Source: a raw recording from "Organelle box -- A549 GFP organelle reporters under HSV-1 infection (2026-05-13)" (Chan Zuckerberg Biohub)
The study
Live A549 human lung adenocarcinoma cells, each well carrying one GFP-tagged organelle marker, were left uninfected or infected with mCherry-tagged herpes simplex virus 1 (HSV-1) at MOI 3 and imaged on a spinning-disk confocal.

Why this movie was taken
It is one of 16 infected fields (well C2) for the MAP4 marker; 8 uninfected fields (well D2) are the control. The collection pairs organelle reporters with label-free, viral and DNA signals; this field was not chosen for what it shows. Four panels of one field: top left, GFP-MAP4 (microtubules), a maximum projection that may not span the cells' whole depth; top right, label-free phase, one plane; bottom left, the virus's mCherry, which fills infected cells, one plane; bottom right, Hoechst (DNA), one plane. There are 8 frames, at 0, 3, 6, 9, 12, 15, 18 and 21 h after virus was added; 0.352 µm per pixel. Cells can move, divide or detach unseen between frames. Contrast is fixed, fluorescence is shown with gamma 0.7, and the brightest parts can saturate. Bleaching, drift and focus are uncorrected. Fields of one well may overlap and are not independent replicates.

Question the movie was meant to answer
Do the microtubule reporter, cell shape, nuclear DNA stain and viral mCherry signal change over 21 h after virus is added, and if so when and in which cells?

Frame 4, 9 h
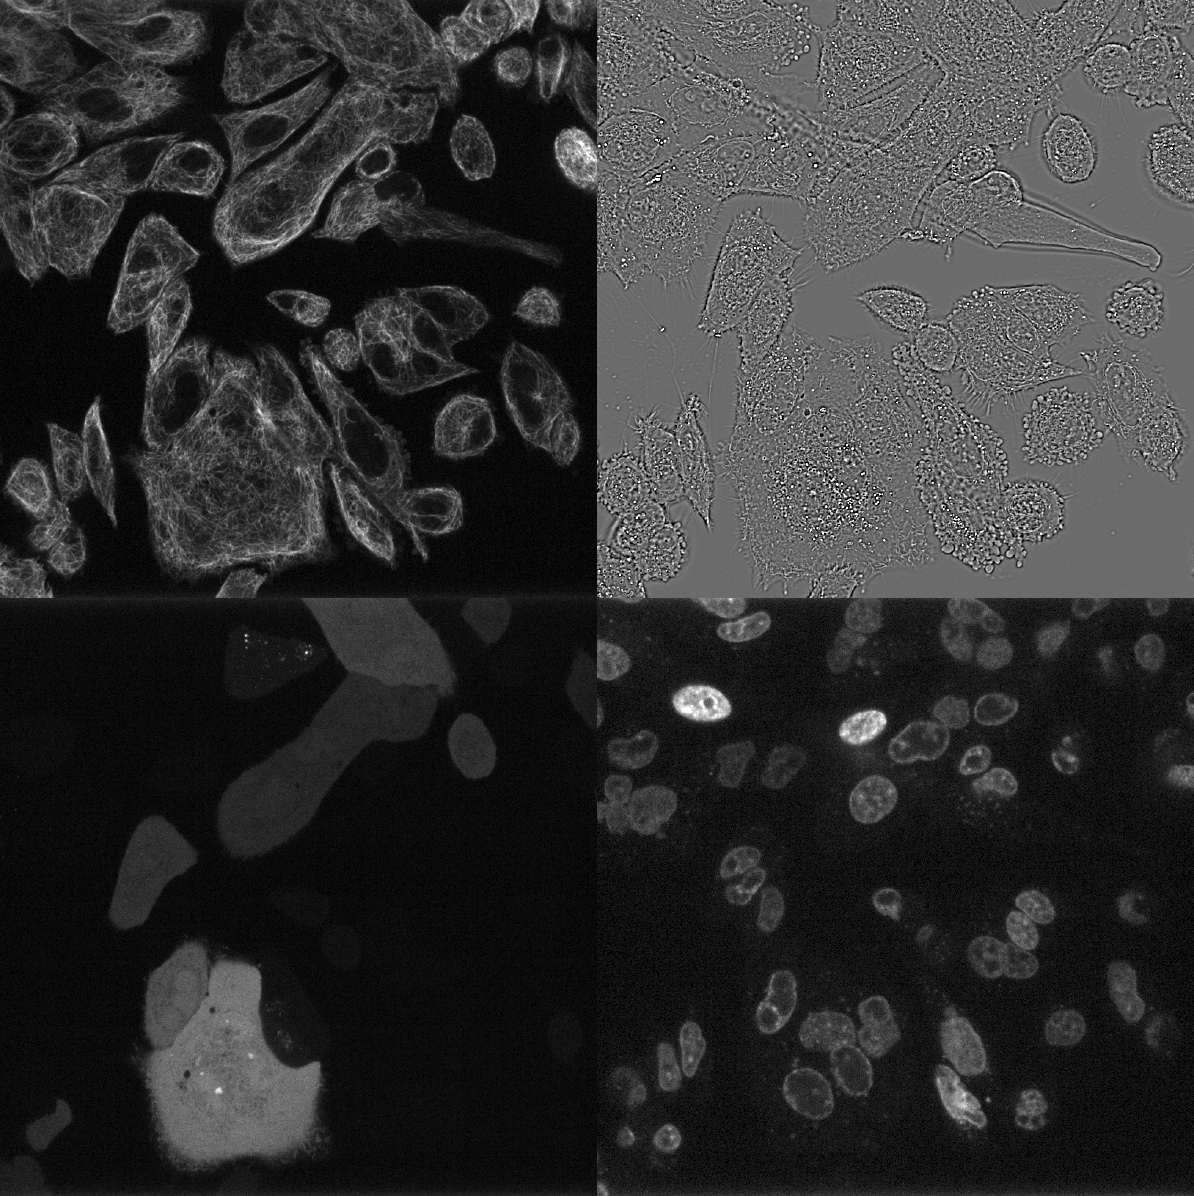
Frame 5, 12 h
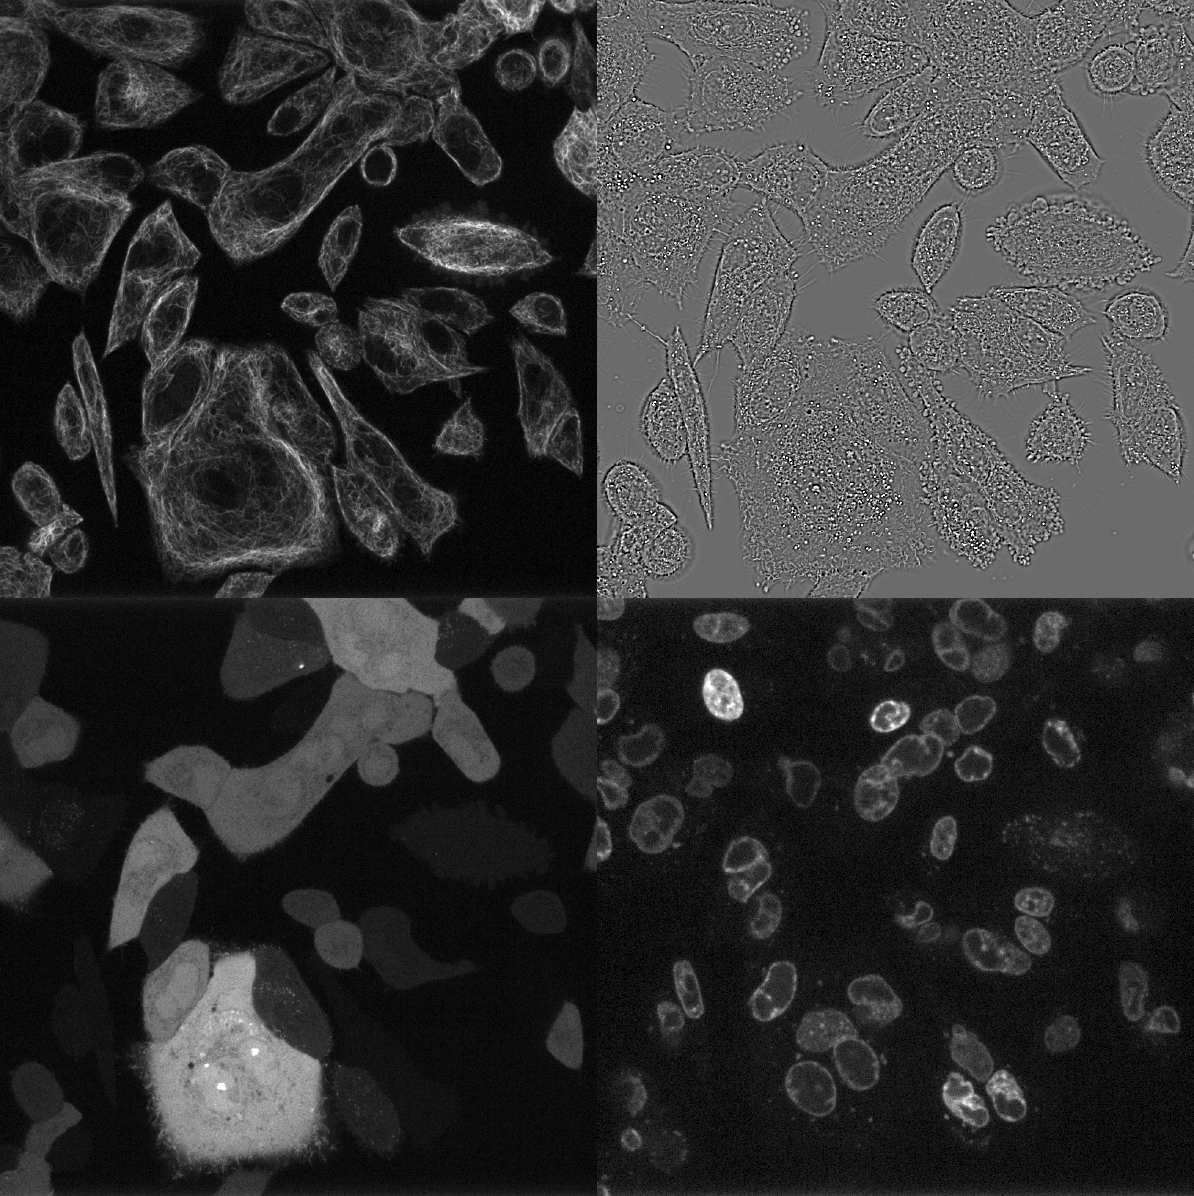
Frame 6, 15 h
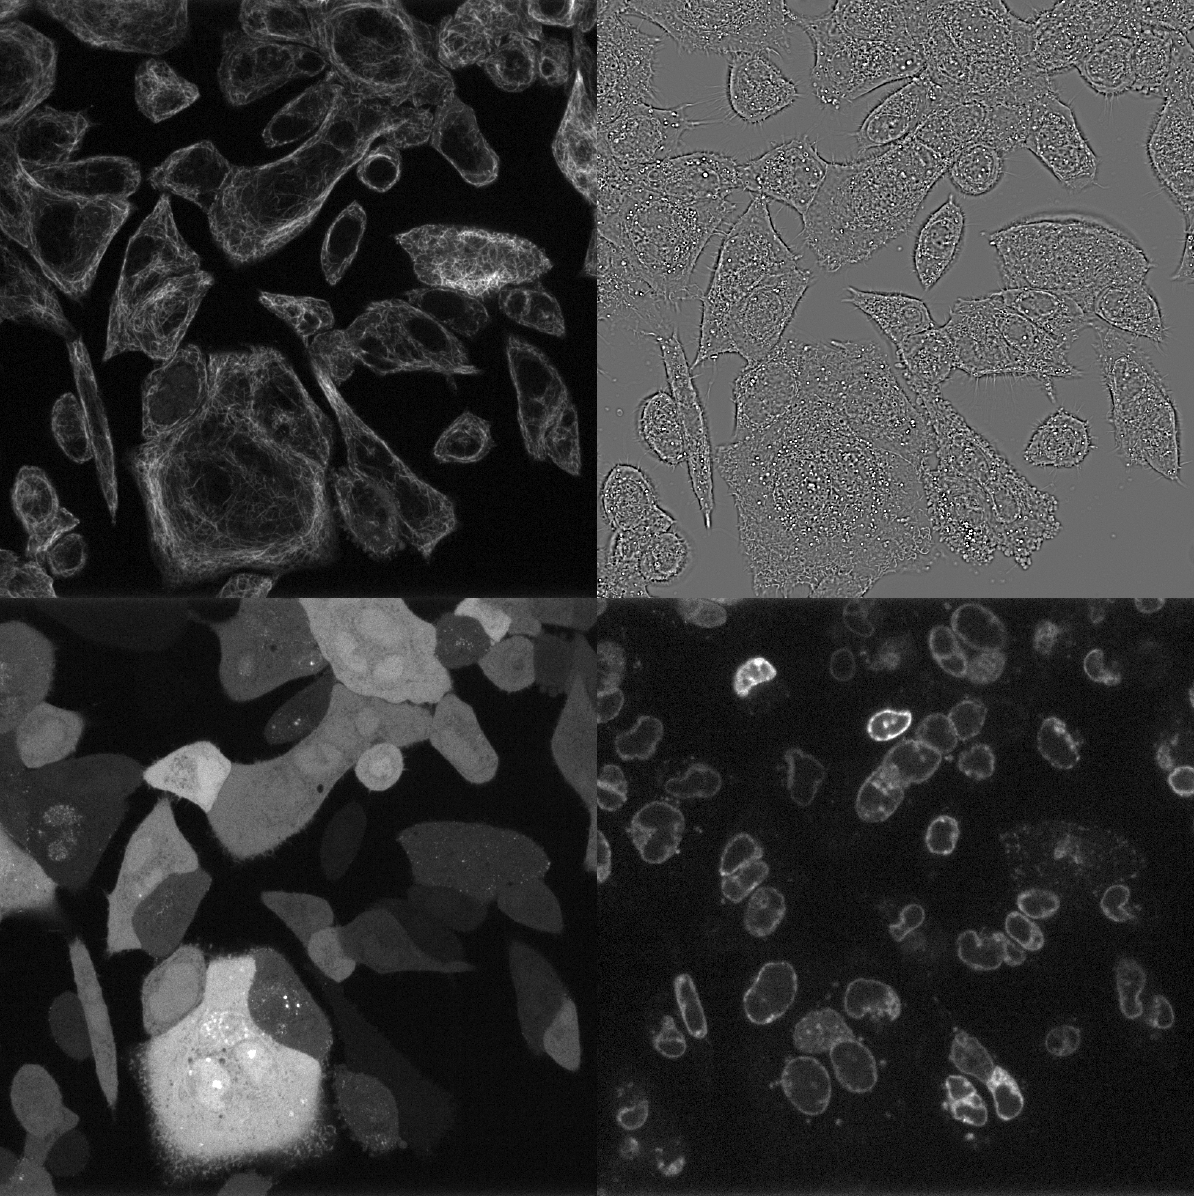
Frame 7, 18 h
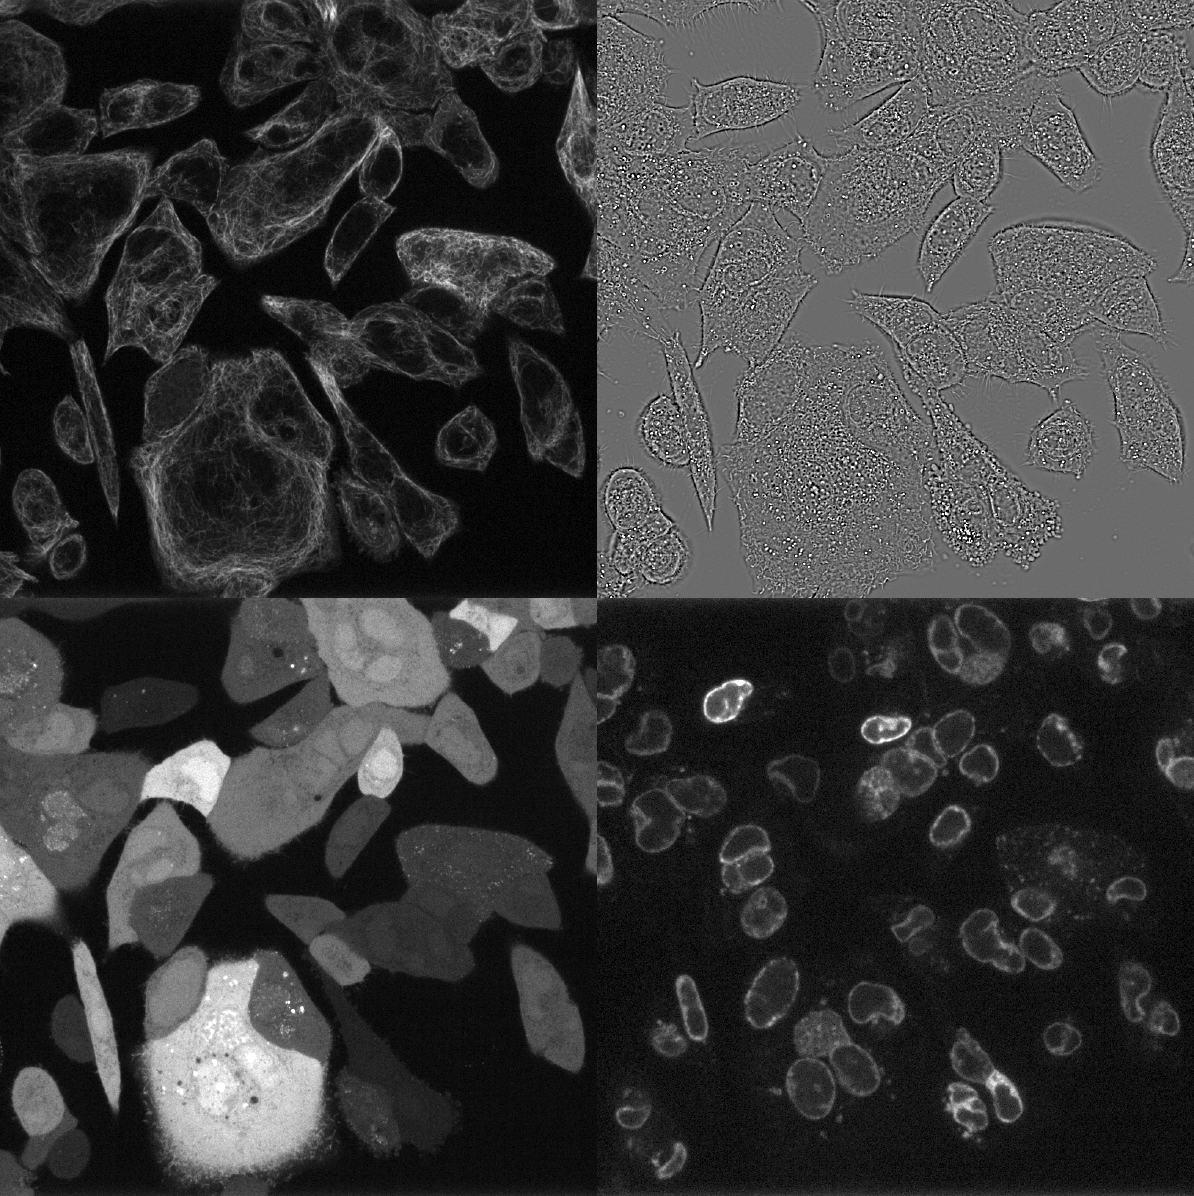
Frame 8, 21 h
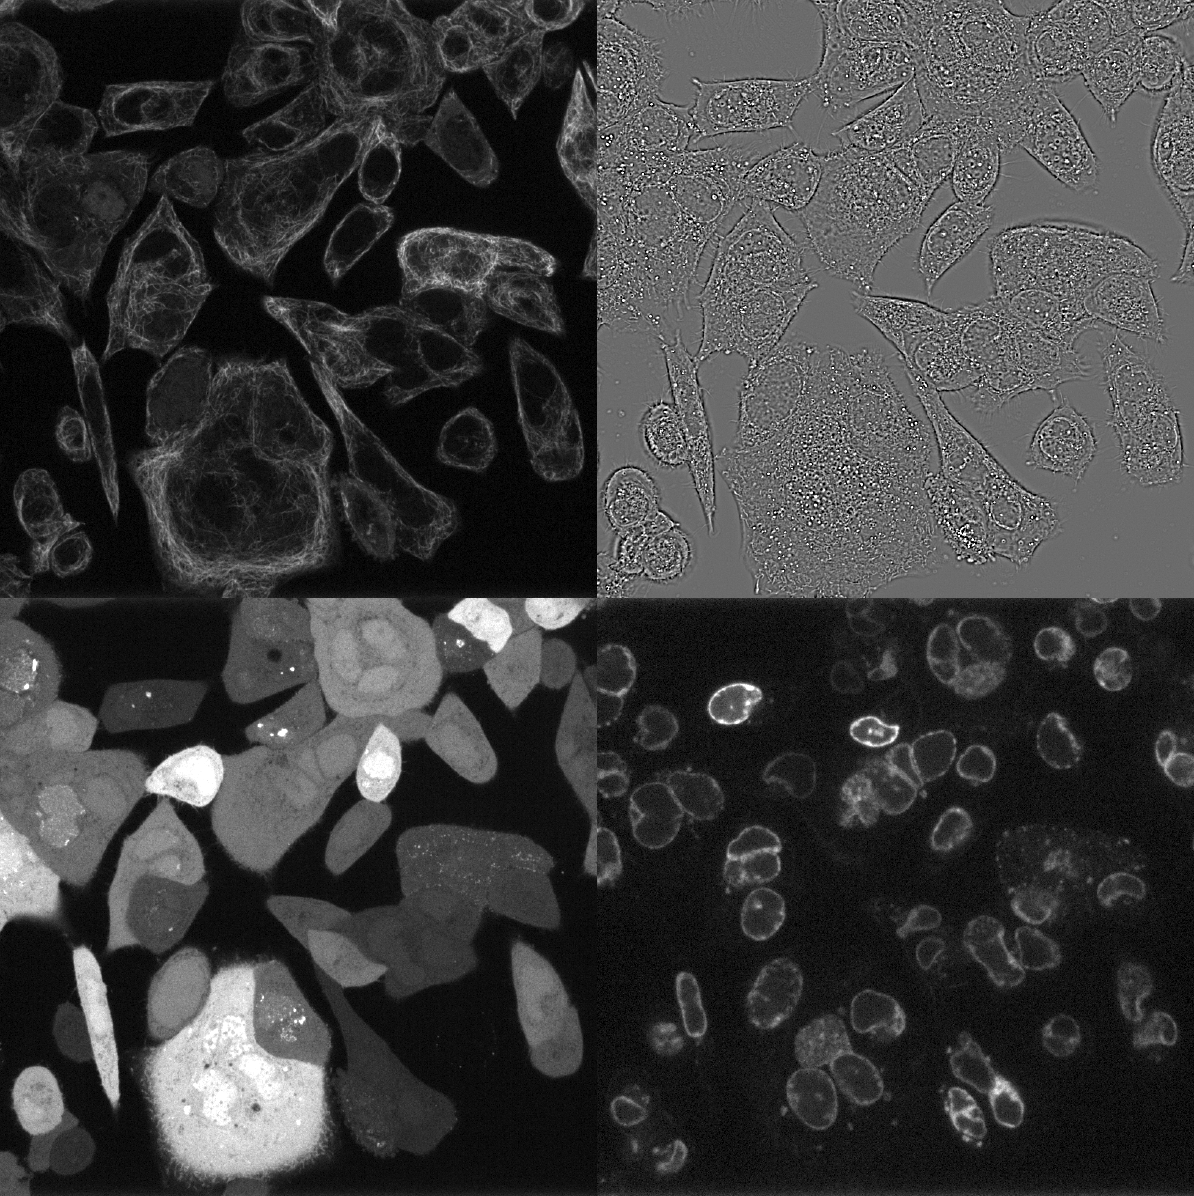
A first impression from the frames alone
Loss of MAP4 filaments and entry of GFP into nuclei do not follow viral mCherry level. Seen: from 15 h some cells exchange filaments for a smooth GFP haze that fills the normally dark nucleus, while the large cell, among the brightest in mCherry, keeps thick peripheral bundles and dark nuclei to 21 h. Known: HSV-1 ICP0 can dismantle microtubules (PMC2882321). Inference: MAP4 release, microtubule loss, GFP-MAP4 cleavage and a leaky nuclear envelope would all give haze but are different biology; the trigger may be time since infection or cell state rather than tagged-protein level.

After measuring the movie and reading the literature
Microtubule reporter leaks into some infected nuclei
In herpes-infected lung cells a green microtubule-binding protein shows up inside 23 of 89 nuclei scored late in infection, and whether it does so is not told by how bright the virus's red protein is at that time, although cells that lit up red earlier are more often affected.

What is untested comes first. No test available here can tell a weakened nuclear barrier from import, nuclear binding or cleavage of GFP-MAP4; that needs single planes, an inert exclusion reporter, tubulin staining and a blot.

What is seen is real. GFP-MAP4 normally stays on microtubules and out of nuclei. In four infected fields of one well, 23 of 89 nuclear spots I scored at 21 h are filled with smooth GFP. All 62 candidates among 379 control nuclei were viewed and none was a hazy interphase nucleus. In the main movie the rounded cell goes from 19 at 9 h to 34 at 12 h and 54 at 15 h; the teardrop and one of two side-by-side nuclei fill only between 18 and 21 h; the small oval cell is weak. The very large cell stays at 19 with mCherry 961, which also excludes bleed-through. The GFP panel is a maximum projection, which can hide or mimic nuclear signal; for the clearest nucleus GFP steps up from about 50 to 85-89 at the nuclear edge, so overlying cytoplasm does not explain it. Weak cases are less secure: the hazy and dark classes overlap.

The link to viral protein is mixed. At 21 h mCherry does not separate hazy from dark nuclei (AUC 0.54, p=0.60; within fields p=0.68). But mCherry at 12 h does, even within fields (p=0.0008; 0.014 and 0.033 with stricter tracking). Being positive by 9 h is associated when pooled (16/23 vs 22/66, p=0.003) but not clearly within fields (p=0.06). So the stage of infection matters, contrary to a reading in which haze is unrelated to the virus; it is not sufficient, because 22 of 38 nuclei positive by 9 h are scored dark.

Filament loss and nuclear entry look separable. About 12 of 23 hazy nuclei have ordinary filament texture around them by an imperfect index, and 2 cells show smooth cytoplasm with dark nuclei (71 vs 13; 103 vs 16). Two fused cells differ: in one the nuclei read 87 and 38 in a cytoplasm with even mCherry, in the other 103 and 59 approach 43 and 52. The first favours a change in the nucleus itself; the second allows a mobile GFP product.

I favour weakening of the nuclear barrier (about 40%), in line with late pore dilation (PMC6584977) beside known microtubule dispersal (PMC2882321). No paper accompanies the record. What is left as new is modest: a live record, nucleus by nucleus, of MAP4 entry in one well.

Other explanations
- Cleavage to a small GFP fragment (about 25%). For: nuclei even out in 1 fused cell. Against: 2 cells with hazy cytoplasm and dark nuclei; 1 fused cell with unequal nuclei. A fragment made in only some cells is not excluded.
- Active import or nuclear binding of MAP4 (about 25%). For: nucleus 87 is above the 49-53 just outside it. Against: nothing decisive; other cytoplasm patches of the same cell read 56-86.
- Projection of cytoplasm over the nucleus (under 5% for the clear cases). Against: step up at the nuclear edge. It does spoil automatic scoring, and may affect the weak cases.
- mCherry bleed-through (under 3%). Against: large cell, mCherry 961 and GFP 19.
- Stage of infection. Partly supported: mCherry at 12 h is higher in hazy nuclei even within fields. Not sufficient: 22 of 38 nuclei positive by 9 h are scored dark at 21 h (13 of those 22 below GFP 25), and the large cell, lit at 6 h, stays dark.
- Mitosis. Smooth GFP does occur in control mitotic cells (4 views). Against for the infected cases: tracked nuclei keep interphase Hoechst rims.

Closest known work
Nearest, opened: PMC2882321 (passages). Same: HSV-1 disperses host microtubules, via ICP0. Differs: Vero cells, fixed alpha-tubulin, globular bodies 4 h after cycloheximide release; the passages read do not report MAP4 in nuclei and cite MAP4 cleavage only for picornavirus 3C protease.
Opened: PMC6584977 (passages). Same: late pore dilation (up to 400 nm at 16 h) and envelope impairment with wild-type HSV-1. Differs: electron microscopy of fixed Vero cells, no living reporter, no comparison with viral signal per cell.
Opened: PMC12818678 (passages): nuclear softening and lamina changes; no reporter entry in the passages read.
Not opened (search openings only): PMC4962089, transient nuclear ruptures in lamin-deficient cells; PMC13399571, fluorescent proteins in nuclei without infection.
Left as new: a live, per-nucleus record that GFP-MAP4 enters a minority of HSV-1-infected nuclei, sometimes with filaments still present. This is a modest addition.

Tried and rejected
- Automatic smoothness classifier missed visible hazy nuclei and flagged mesh; it failed its positive control and was dropped.
- Minimum-disc nuclear GFP over all nuclei: no correlation with mCherry (rho at most 0.06 in size) or with onset (rho -0.02, 0.09, 0.16, all p>0.2), but filaments contaminate it.
- Template tracking is unreliable for some spots (the teardrop's early values are off the cell), hence score cut-offs.
- Earlier draft said filaments re-form in the C_2_11 fused cell. A texture index moves only 32, 37, 40 at 15, 18, 21 h in a fixed box that includes neighbours, so that claim is withdrawn.
- The surrounding-filament index also picks up neighbours and the nuclear rim, and does not cleanly separate one reference cell: smooth cytoplasm gives 10.9 and 34.1 in two cells, dark-spot median 59. The 12 of 23 count is therefore approximate.
- Labels not blind; nuclei sharing a cell counted separately.
- Scripts that stopped with errors: checks (after its main tables), 22.

